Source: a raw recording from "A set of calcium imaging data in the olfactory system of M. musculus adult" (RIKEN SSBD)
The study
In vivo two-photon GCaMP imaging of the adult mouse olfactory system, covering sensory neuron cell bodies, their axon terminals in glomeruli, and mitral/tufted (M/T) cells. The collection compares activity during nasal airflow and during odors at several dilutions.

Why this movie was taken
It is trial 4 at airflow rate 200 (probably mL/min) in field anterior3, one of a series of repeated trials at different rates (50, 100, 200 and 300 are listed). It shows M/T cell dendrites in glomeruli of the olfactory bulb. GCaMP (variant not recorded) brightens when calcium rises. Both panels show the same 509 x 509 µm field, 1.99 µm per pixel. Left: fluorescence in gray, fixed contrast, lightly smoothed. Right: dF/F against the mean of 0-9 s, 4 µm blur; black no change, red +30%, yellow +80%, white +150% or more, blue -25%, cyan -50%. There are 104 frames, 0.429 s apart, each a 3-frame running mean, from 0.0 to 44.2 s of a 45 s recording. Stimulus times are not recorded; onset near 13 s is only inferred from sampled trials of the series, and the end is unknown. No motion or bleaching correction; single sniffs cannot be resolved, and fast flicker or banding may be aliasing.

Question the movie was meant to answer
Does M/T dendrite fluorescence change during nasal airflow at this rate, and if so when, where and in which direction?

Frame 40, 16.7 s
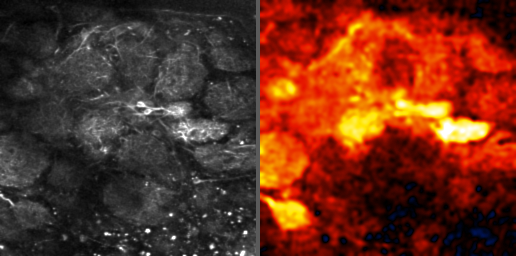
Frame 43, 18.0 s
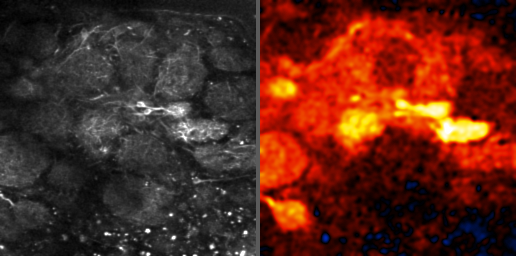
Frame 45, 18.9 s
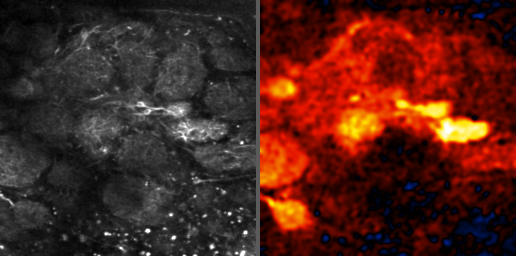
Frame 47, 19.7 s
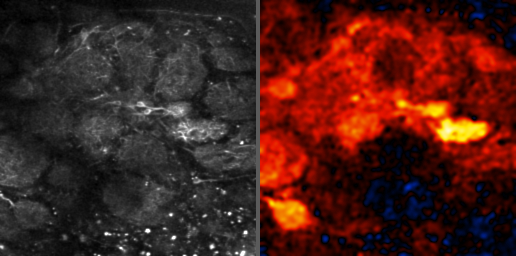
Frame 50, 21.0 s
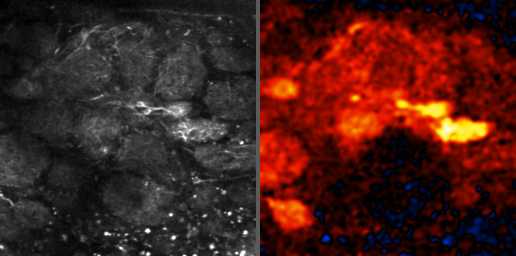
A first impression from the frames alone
Tufts that lose their airflow response early are the ones that rise after airflow ends. The middle upper glomerulus is the weak gap among its upper neighbours from about 16.3 to 20.2 s and again at 22.3-23.6 s. Almost the same outline is raised by about 6-7% at 27.0-27.9 and 30.9 s. The glomerulus just below the central one falls from about +60% to baseline by 18.9 s, goes slightly negative by 24 s, then gains 3-5% at about 30-35 s. The small left-lower glomerulus keeps little sustained signal and is raised from 24.9 s. The well-sustained central glomerulus instead dips. Tufts held down by inhibition or depressed synapses during flow could rebound when flow stops, while strongly used tufts undershoot. The notes treat these rises one by one; an inverse link between sustained drive and aftereffect is a new, testable rule. Three rising and one dipping glomerulus are too few to prove it.

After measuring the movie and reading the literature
Some glomeruli brighten seconds after airflow ends
In one field of one mouse's smell-relay dendrites, three of 20 clusters tend to brighten again several seconds after airflow ends (one of them in all six recordings), but how early a cluster lost its response during the airflow does not predict which ones do so.

Tests that would prove an airflow-OFF response (no flow, varied duration, breathing record, blocked inhibition) could not be run, so what follows is pattern, not mechanism.

After nasal airflow ends, most of 20 mitral/tufted glomeruli in this field return to near baseline, but five do not. I measured this trial and five others of the same field after motion correction. At 26-35 s the small left-lower glomerulus is raised by 16% on average at rate 200, the middle upper by 6% and the one below the central by 5%; the central one and one at upper right are lowered by 7 and 5.5%. The small left-lower rise exceeds twice the pre-stimulus noise in 6 of 6 movies, the middle upper in 5, the below-central in 4, and the central dip in 5. The small glomerulus is dim, which inflates its percentage. The rises follow glomerular outlines and fade by 44 s, so noise, motion or averaging is a poor explanation. The dips persist and may partly be bleaching or focus drift.

The proposed rule is that tufts losing their response early are those that rise afterwards. Only 1 of the 3 risers fits. Below-central kept 6% of its peak; the middle upper kept 22%, like its neighbours; the small one 23%, near the dipping central glomerulus at 27%. Both halves of the large lower glomerulus lost the response most completely and did not rise. Over 20 glomeruli rho is -0.14, p 0.54, and no single movie reaches p<0.05, although rate 50 comes near (-0.41, p 0.07).

Some measurements lean the other way. A weak initial peak goes with a larger late change in 6 of 6 movies, with p<0.05 uncorrected in 4. Absolute sustained signal shows a similar but weaker trend that disappears once peak is allowed for. An inverse relation to response strength, rather than to early loss, therefore remains possible.

At rate 50 the sustained signal is gone in 17 of 20 glomeruli, yet the late pattern still matches rate 200 (r 0.84; 0.76 without the strongest riser). Glomerular identity predicts the after-response better than early loss does. Fast rebound is unlikely for the small glomerulus, which stayed above baseline in 5 of 6 movies; below-central dipped first in all six.

The closest result opened is PMC3578271: OFF responses to odour in 2% of responding glomerular regions. Sniff bursts can mimic offsets (PMC3610170). The probable source, Iwata et al. 2017, was not readable. What is left as new is a repeatable late rise after airflow in one field, its cause untested.

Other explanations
1. Inverse rule on early loss (first reader). For: 1 of 3 risers fits; 5 of 6 per-movie rhos are negative, rate 50 nearest at -0.41, p 0.07. Against: rate-200 rho -0.14; three counterexample ROIs; 16-px tiles give 0.00 to +0.31. About 10%.
2. Inverse relation to initial response strength. For: 6 of 6 negative, 4 with p<0.05 uncorrected. Against: found post hoc, repeats of one field, partial p 0.09 given sustained signal; tiles give only -0.22 to +0.08. About 25% as a real contributor.
3. Fast post-inhibitory rebound. For: below-central dips to -2 to -5% before rising in 6 of 6. Against: small-left stayed above baseline in 5 of 6 (it reached -3.7% at rate 50); rises take seconds. Needed GABA-A block: cannot be run. About 15% for below-central.
4. Drift, focus or bleaching. For: shift accumulates to about 0.3-0.4 px; the central dip persists (-4 to -8% at 42-44 s) and shrinks to -2.9% after linear drift subtraction; axial drift cannot be measured. Against: rises fade by 44 s, have glomerular outlines, and repeat. About 5% for the rises, 35% for part of the dips.
5. Residual odour or a breathing change at flow end. No trace of either; cannot be tested. About 30%.
6. Spontaneous activity. Pre-stimulus excursions in small-left at most 6.8%; late timing repeats in 6 of 6. About 3%.

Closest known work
Nearest opened: PMC3578271 (passages): OFF responses to odour end in mouse juxtaglomerular cells (3%) and in 2% of 91 responding glomerular regions, with stimulus-duration controls for OFF cells. Same: selective calcium rise after stimulus end. Differs: odour not airflow, juxtaglomerular preparation. Left as new: a repeatable late rise in 3 of 20 M/T glomeruli after airflow, in one field.
PMC8059884 (opened, passages): some glomeruli return slowly to baseline after odour; cites Balu and Strowbridge 2007 on mitral rebound. Differs: glutamate sensor, odour.
PMC3610170 (opened, passages): apparent offset responses in awake mice from sniff bursts; supports rival 5.
PMC7378796 (opened, passages): cites Iwata 2017 on sniff-locking; no after-response in passages read.
PMC5719977 (opened, passages): no offset or rebound result in passages returned; abstract reports adaptation to continuous odour.
PMC11908152 (opened, no match).
PMC4585128 (abstract only): habituation after 30 s odour from reduced peripheral input; tests a later stimulus.
PMC6397952 (abstract only): ON/OFF-like responses to concentration change.

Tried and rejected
Could not be run: no-flow control, varied duration, GABA-A block, breathing record, other fields.
Processing as a cause: the 3-frame mean spreads signal by under 0.5 s and cannot make rises 2-10 s after the fall; dF/F was recomputed from the gray panel, so the colour map is not the source; normalisation and unsubtracted offset affect percentages (small-left especially) but not the sign, and the absolute rise remains. Single-plane excerpting leaves axial drift open.
Registration, rings and linear drift subtraction did not remove the rises. No duplicate frames.
Rule tests: nine windows and dropping the strongest riser failed to show it. Tiles gave the opposite sign, once significantly in split-half (rho +0.08 p 0.28; +0.21 p 0.004, tiles not independent). Injected slope -0.1 was found in 98.9% and -0.05 in 63% of simulations, with trial noise only, so power is overstated.

